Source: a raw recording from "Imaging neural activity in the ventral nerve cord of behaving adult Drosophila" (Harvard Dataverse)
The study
The authors open the dorsal thorax of adult flies to image nerve cord neurons by two-photon microscopy while the tethered fly can move its legs on an air-supported ball.

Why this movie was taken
It is one of many whole trials made to learn when Moonwalker Ascending Neurons (MANs), which project from nerve cord to brain, are active. Earlier work had activated them artificially; their natural activity was unknown. MAN split-GAL4 drives GCaMP6s (cyan, calcium) and tdTomato (red, activity-independent) in an adult female; overlap is white. Left: x-z cross-section of the neck connective cutting MAN axons; a dorsal and a ventral pair are labelled, but spots are not individually identified and others may appear. 0.104 µm/px horizontally; depth scale unknown. Right: simultaneous infrared side view, with a computed yellow tint on moving pixels; black where video is missing (it covers 0.8-245.4 s). 300 frames, 0.821 s apart, each a mean of 2 scans, smoothed, without added motion correction. Shared shifts or changes in both colours suggest tissue motion. Single snapshots do not resolve steps or walking direction. No air puff was recorded.

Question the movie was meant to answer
Does calcium in MAN axons change during spontaneous behaviour, and if so, with which movements?

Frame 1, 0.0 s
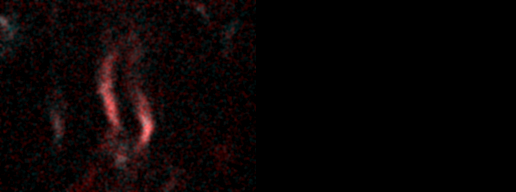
The neck connective is the cable through which the fly's nerve cord and brain exchange signals, and Moonwalker Ascending Neurons (MANs) send axons up it from cord to brain. In earlier work, artificially activating these cells as part of the moonwalker circuit promoted backward walking, but that does not tell us when they fire naturally. Spikes travelling along an axon open voltage-gated calcium channels, and GCaMP6s brightens as it binds the calcium that enters. Its slow response means it reports bouts of firing rather than single spikes or steps. tdTomato fills the same axons regardless of activity, so a rise in GCaMP6s alone suggests firing, whereas changes shared by both suggest tissue movement. The experiment asks which spontaneous movements accompany such rises.

At this moment, the two most strongly labelled axon profiles, side by side near the middle of the section, are dominated by tdTomato with comparatively little GCaMP6s, consistent with low calcium. They look stretched in depth probably because optical resolution is poorer along that axis. Fainter profiles on either side carry more balanced signals, but a single frame cannot separate activity from differences in expression. Behaviour video has not started, so whether the fly is resting or moving is unknown.

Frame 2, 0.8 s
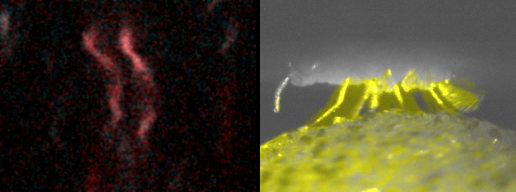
The fly is moving vigorously: most of its legs and much of the ball's surface are flagged as moving, so the legs are probably driving the ball in a bout of walking, although direction cannot be read from one moment. The two main MAN axon profiles still show mostly tdTomato with little GCaMP6s, so leg movement is not accompanied by an obvious calcium rise here. That argues against these axons simply signalling any leg movement, but weakly, because GCaMP6s lags firing and we do not know when this bout began.

Both profiles have shifted and bent together, in a way calcium cannot explain. Leg and body muscle contractions probably tug on the neck connective and displace it while each section is being scanned. Their wavy outlines therefore probably reflect movement as well as the poor depth resolution invoked earlier, and the fainter profiles' dimming may likewise be displacement rather than reduced firing.

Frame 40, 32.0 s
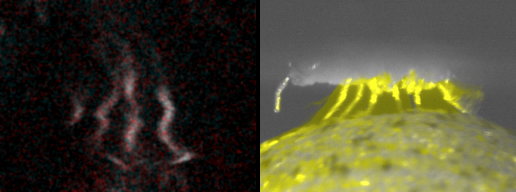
The two main MAN axons had a long bout of raised calcium, fell to a clear low, then fired again. GCaMP6s climbed in steps from 4.9 s while the legs drove the ball, overtook tdTomato at 10.7 s, stayed high until about 20 s with its maximum near 18 s, and reached a low at 28.7 s. Within two frames it was back to balance at 30.4 s, and it is intermediate now. tdTomato did not rise in proportion, and the neighbouring profile to one side stayed tdTomato-rich, so displacement cannot easily explain this. Both axons probably fired together in repeated bursts.

The ball was being driven through almost the whole interval, including the decline and the low, so walking alone does not drive these axons. Forelegs extended off the ball both near the peak and at 2.5 s, when calcium was low, so that posture is a poor correlate.

The branched, doubled profiles probably come from averaging scans of a moving connective rather than from extra axons.

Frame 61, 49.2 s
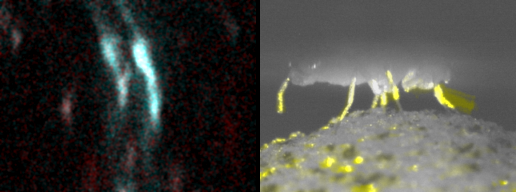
The two main MAN axons fired in at least three more bursts, each beginning while the legs were driving the ball. GCaMP6s rose at 36.1-36.9 s, at 43.5 s and again at 47.6-48.4 s, the last reaching the strongest level of this interval, held at 49.2 s. Between them it fell to tdTomato dominance at 41.9 s, in the middle of vigorous walking. The side profile stays tdTomato-rich, so displacement cannot explain the difference.

The high signals in the pauses at 37.8 and 45.1 s were left over from walking: calcium was already falling by 38.6 and 46.0 s with the ball still, even while forelegs moved off it at 46.0 s. Neither stillness nor foreleg movement therefore looks like the trigger, and walking is not enough by itself. A thin strand hanging from the tip of the abdomen swung widely at 45.1 s, just after calcium rose, so abdominal movement is another candidate. The axons look less distorted while the ball is still, supporting locomotor tugging on the connective.

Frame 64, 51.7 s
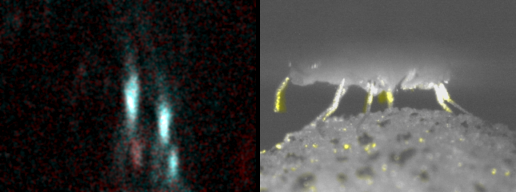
The two main MAN axons kept their calcium raised through a short burst of vigorous leg movement, probably because they kept firing. The legs drove the ball strongly at 50.1 and 50.9 s. Both axons then looked dimmer and smeared, but GCaMP6s and tdTomato fell together, and the apparent extra profiles at 50.9 s probably come from averaging two scans of a shifting connective. Once the ball was almost still at 51.7 s, compact, GCaMP6s-rich profiles reappeared within one frame, so the dimming was probably displacement rather than silenced firing.

Raised calcium can therefore coincide with ball-driving movement. Slow decay of the sensor does not explain it: in the preceding pauses GCaMP6s lost about a fifth of its level relative to tdTomato per frame, yet across this burst it is almost unchanged. The legs on the ball are now nearly still, so no large leg swing accompanies the signal at this moment. Deeper in the section, one small profile is GCaMP6s-rich and its neighbour tdTomato-rich, so MAN axons may differ in activity or expression.

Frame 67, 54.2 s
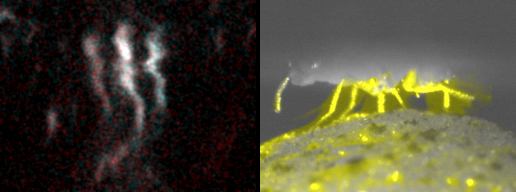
The two main MAN axons were already losing calcium before the fly resumed vigorous walking. From 51.7 to 53.4 s their GCaMP6s fell by nearly a third relative to tdTomato while the ball stayed nearly still. The profiles remained compact, so displacement is an unlikely cause. Firing had therefore probably stopped about when the ball did, with the slow sensor reporting its decline. The axon nearer the side profile approached balance by 53.4 s while its partner stayed GCaMP6s-rich, so the pair may differ in activity or in sensor level.

Stillness thus does not sustain the signal, and walking did not start this decline. A brief foreleg movement at 52.5 s also brought no rise, so not every leg movement recruits these axons.

At 54.2 s the legs drive the ball strongly and the profiles shift and bend together, probably because the connective is being tugged. GCaMP6s and tdTomato are roughly balanced; the decline has levelled off, which hints at renewed firing. The additional wavy strand may be a displaced copy or another axon.

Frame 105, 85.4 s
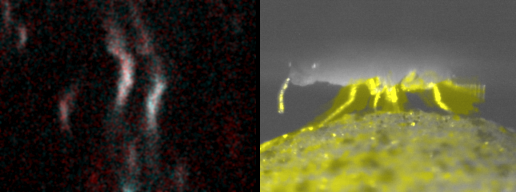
The two main MAN axons lost calcium through walking with one brief rebound, emptied during a pause, then fired twice more. GCaMP6s was below tdTomato by 60.7 s, rebounded at 62.4 s, and was low again by 65.7 s. It kept falling while the ball was still, reaching strong tdTomato dominance at 69.8 s, so stillness does not recruit these axons.

Walking resumed at 70.6 s, and GCaMP6s roughly tripled between 72.2 and 73.9 s, just as the ball came to rest and the strand at the abdominal tip was swinging. By 74.7 s it was already declining, though legs still moved on the still ball, so the burst belongs to the end of the walking bout. The side profile remained tdTomato-rich, so a shared optical change is unlikely.

Calcium then drained to another low at 83.7 s although the ball was driven almost throughout, and jumped back towards balance within two frames, now, during the same walking bout. Walking therefore accompanies both silence and abrupt firing; a particular phase or direction might matter, but these samples cannot identify it.

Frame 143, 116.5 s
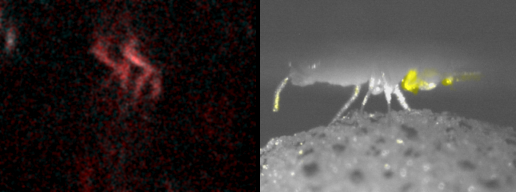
The two main MAN axons emptied of calcium during a long pause and refilled only after walking resumed. GCaMP6s peaked at 86.2 s as the ball slowed, then fell smoothly over the ten-second pause that began at 87.0 s, with a time constant of about two seconds. It was near its floor by 92 s and stayed flat until the ball moved again at 97.7 s. That smooth fall fits the slow sensor reporting that firing stopped at about the moment walking did. Small foreleg movements on or above the still ball left no mark on it.

Once walking resumed, calcium recovered partly at 101.0-102.6 s, then doubled within one frame at 110.0 s during vigorous walking. It was already declining by 111.6 s, and is low again now although forelegs are moving off a still ball. Foreleg rubbing or swinging is therefore an insufficient trigger.

At 96.0 s the side profile kept its usual GCaMP6s while the main pair was tdTomato-rich, so a general loss of GCaMP6s detection is unlikely. The present bending shows that movements other than walking probably also tug the connective.

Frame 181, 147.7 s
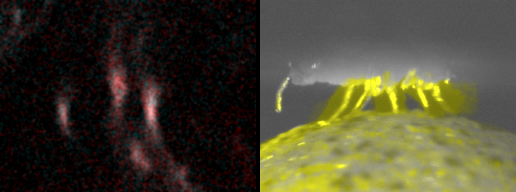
The two main MAN axons stayed low in calcium into renewed walking, then recovered slowly and weakly. GCaMP6s reached its floor at 119-121 s and was still low at 127.2 s, despite several seconds of vigorous walking. From 128.9 s it crept up to an incomplete recovery at 132-133 s, about half the level of the earlier strong bouts, and stayed there until 137.1 s. It was low at 142.0 s in a brief pause, and two small rises followed, at 143.6 s as the ball stopped and at 146.9 s in walking. The climb spread over several seconds instead of one or two frames, which suggests sparse, intermittent firing.

When a leg was held off a nearly still ball at 132.1 s, calcium had already been climbing for three seconds during walking; the same posture accompanied low calcium at 119.0 s, so it does not explain the firing. Walking is as inconsistent, being present at both the low and the recovery.

The axon farther from the side profile is slightly richer in GCaMP6s here, suggesting unequal activity or sensor level. The extra fragments beside the pair are probably displaced copies made by the moving connective.

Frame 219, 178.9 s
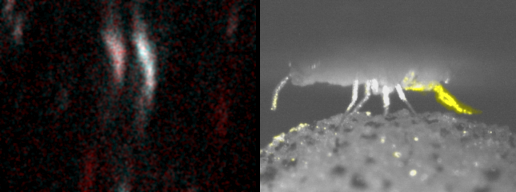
The two main MAN axons fired in several separate bursts, together rather than one by one. Weak rises at 149.4 and 156.8 s were followed by a sharp one at 164.2 s, when GCaMP6s more than doubled relative to tdTomato in one frame as a bout of ball movement came to an end. Others peaked at 171.5 and 178.1 s, again as the ball slowed or stopped. Calcium fell in every pause between them: through 153.5-154.3 s, after 165.0 s, and at 172.4 s.

The axon farther from the side profile is richer in GCaMP6s now, but it was about a quarter richer at the low of 158.4 s too, and the two rose and fell in step. Most of the difference is therefore probably fixed, from sensor level or imaging depth; the somewhat wider gap now could reflect unequal firing.

The present rise began while the legs were driving the ball, so this pause did not start it. With the ball still and a foreleg extended and moving off it, the signal has already begun to fall, which fits slow GCaMP6s decay outlasting the firing.

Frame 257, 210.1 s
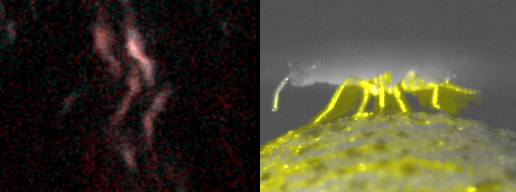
The two main MAN axons emptied of calcium during a long pause, then fired in four bursts once the fly moved again. From 178.9 s GCaMP6s fell smoothly over about five seconds to almost pure tdTomato and stayed there to 186.3 s, with the ball still and only forelegs stirring. The profiles stayed compact, and a more distant profile kept its GCaMP6s, so displacement or lost detection explains this poorly. Firing had probably stopped with the walking.

Walking resumed at 187.1 s, but calcium rose only at 189.6-190.4 s, near the end of that bout, when the strand at the abdominal tip made one of its widest swings. It halved in the pause to 192.9 s, jumped to dominance at 194.5 s during vigorous walking, was low again at 198.6 s and surged back by 200.3 s. A smaller rise came at 208.5 s, and tdTomato now prevails.

The pauses thus contain only falls, while walking contains both falls and all the rises, so these axons probably need something that happens within ball-driving bouts. The present broken, kinked profiles again fit tugging on the connective.

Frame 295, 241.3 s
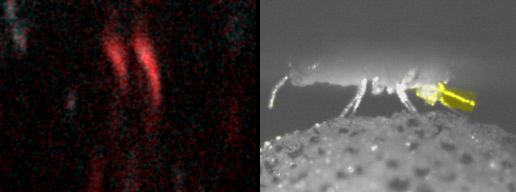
The two main MAN axons completed three calcium cycles and are now almost purely tdTomato, among the clearest lows so far. GCaMP6s peaked at 211.8 s in walking and fell through the pause of 215.0-218.3 s although forelegs kept moving. It overtook tdTomato by 220.8 s after the ball restarted at 219.2 s, then faded by 225.7 s with legs and ball still. It surged again at 228.2 s, soon after the ball restarted at 226.5 s, and held to 231.5 s. The side profile keeps nearly the same GCaMP6s level throughout, so a shared optical change is unlikely.

GCaMP6s then declined through further walking and drained away in the pause from 235.6 s, while forelegs moved off a still ball. This movement, possibly grooming, did not sustain firing.

All three rises came while the ball was being driven, and the two that followed pauses began within about two seconds of its restarting. Earlier walking often coincided with low calcium, so brief firing at particular moments, such as movement onset or a posture change, could reconcile this, but it remains a guess.

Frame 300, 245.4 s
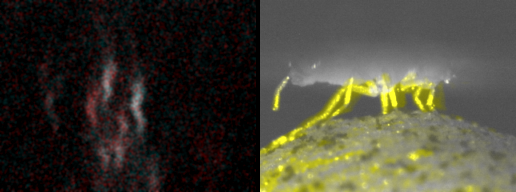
The two main MAN axons probably began a new calcium rise about two to three seconds into a walking bout. The legs started driving the ball at 242.9 s, yet tdTomato still dominated both axons at 243.8 s and largely at 244.6 s, during the most vigorous movement. GCaMP6s has now risen to match or exceed it in one pair of profiles, while a second, similarly spaced pair beside it stays tdTomato-rich.

These may be the same two axons, caught by two scans of a moving connective just before and after calcium rose. If so, the rise took well under a second, suggesting an abrupt burst. Other labelled axons shifting into the section remain possible, and compact later frames would help decide.

The delay weakens my guess that movement onset triggers firing, because GCaMP6s would probably have brightened sooner. Ball motion now looks weaker, so a change within the bout, such as slowing, is a candidate.

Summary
Moonwalker Ascending Neurons (MANs) carry signals from nerve cord to brain. When their axons fire, calcium enters and GCaMP6s brightens relative to tdTomato, slowly enough that bouts rather than single spikes are reported. The two main axons began low and then fired in more than twenty bursts, commonly 4-12 s apart. The strongest were at 11-20, 37, 43-52, 110, 194 and 200 s; the bursts between 121 and 160 s were weak. From deepest low to highest peak the GCaMP6s-to-tdTomato ratio changed about ninefold, and the two axons rose and fell almost identically. Rises began while the legs drove the ball or in the frame in which it stopped. In longer pauses, as at 87-97, 114-119, 179-186 and 236-242 s, calcium decayed with a time constant of roughly 2 s and settled near the same floor, even while forelegs moved off the ball. Walking bent, shifted and sometimes doubled the profiles, probably because moving muscles tugged the neck connective. The ratio also changed in compact profiles, so displacement does not explain the bursts.

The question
The movie answers the question partly. Calcium in MAN axons clearly changes during spontaneous behaviour: compare tdTomato dominance at 96.0 and 183.8 s with GCaMP6s dominance at 49.2 s. The change is linked to ball-driving movement. Across 60 consecutive still-ball frame pairs the ratio fell in 58 and never rose appreciably; foreleg movement on a still ball brought no rise in 25 of these. A second trial of the same fly shows no clear rise in 43 such pairs, and in another fly calcium also drains during long pauses. Walking is not sufficient, because calcium was low during it at 28, 83 and 121 s. Bursts tended to come in the last two seconds before the ball stopped, so a particular kind or phase of ball-driving probably matters. In other work MANs respond most to pushing of the ball and backward walking, and more weakly to forward walking (PMC10076225). That would fit, but this movie does not resolve pushing or walking direction.

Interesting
1. A thin strand hanging from the abdominal tip swings most when the axons fire: its motion correlates with inferred firing at about 0.55, and still at about 0.45 within walking, in this trial, with similar values in a second trial of the same fly. It often swings widely at bursts (45, 74 and 190 s). MANs may report, or share a drive with, abdominal movement or a whole-body effort such as pushing. The correlation is fairly certain; the meaning is a guess, since the strand may be shaken passively. Test with tracked abdomen, leg and ball kinematics, and with the ball removed.

2. The two main axons are nearly copies of each other (correlation 0.98). The one farther from the side profile is slightly richer in GCaMP6s in almost every compact frame, at lows as well as peaks. A shared, bilateral input with a mostly fixed difference in sensor or depth is likely, with little sign of a turning signal. Test with motion-corrected single-axon traces against turning.

3. The side profile kept a nearly constant GCaMP6s-to-tdTomato ratio while the main pair changed severalfold. It may be a labelled axon from another cell type or a silent MAN. Confidence is moderate for the difference, low for identity. Test by tracing axons to their cell bodies and imaging single-cell lines.

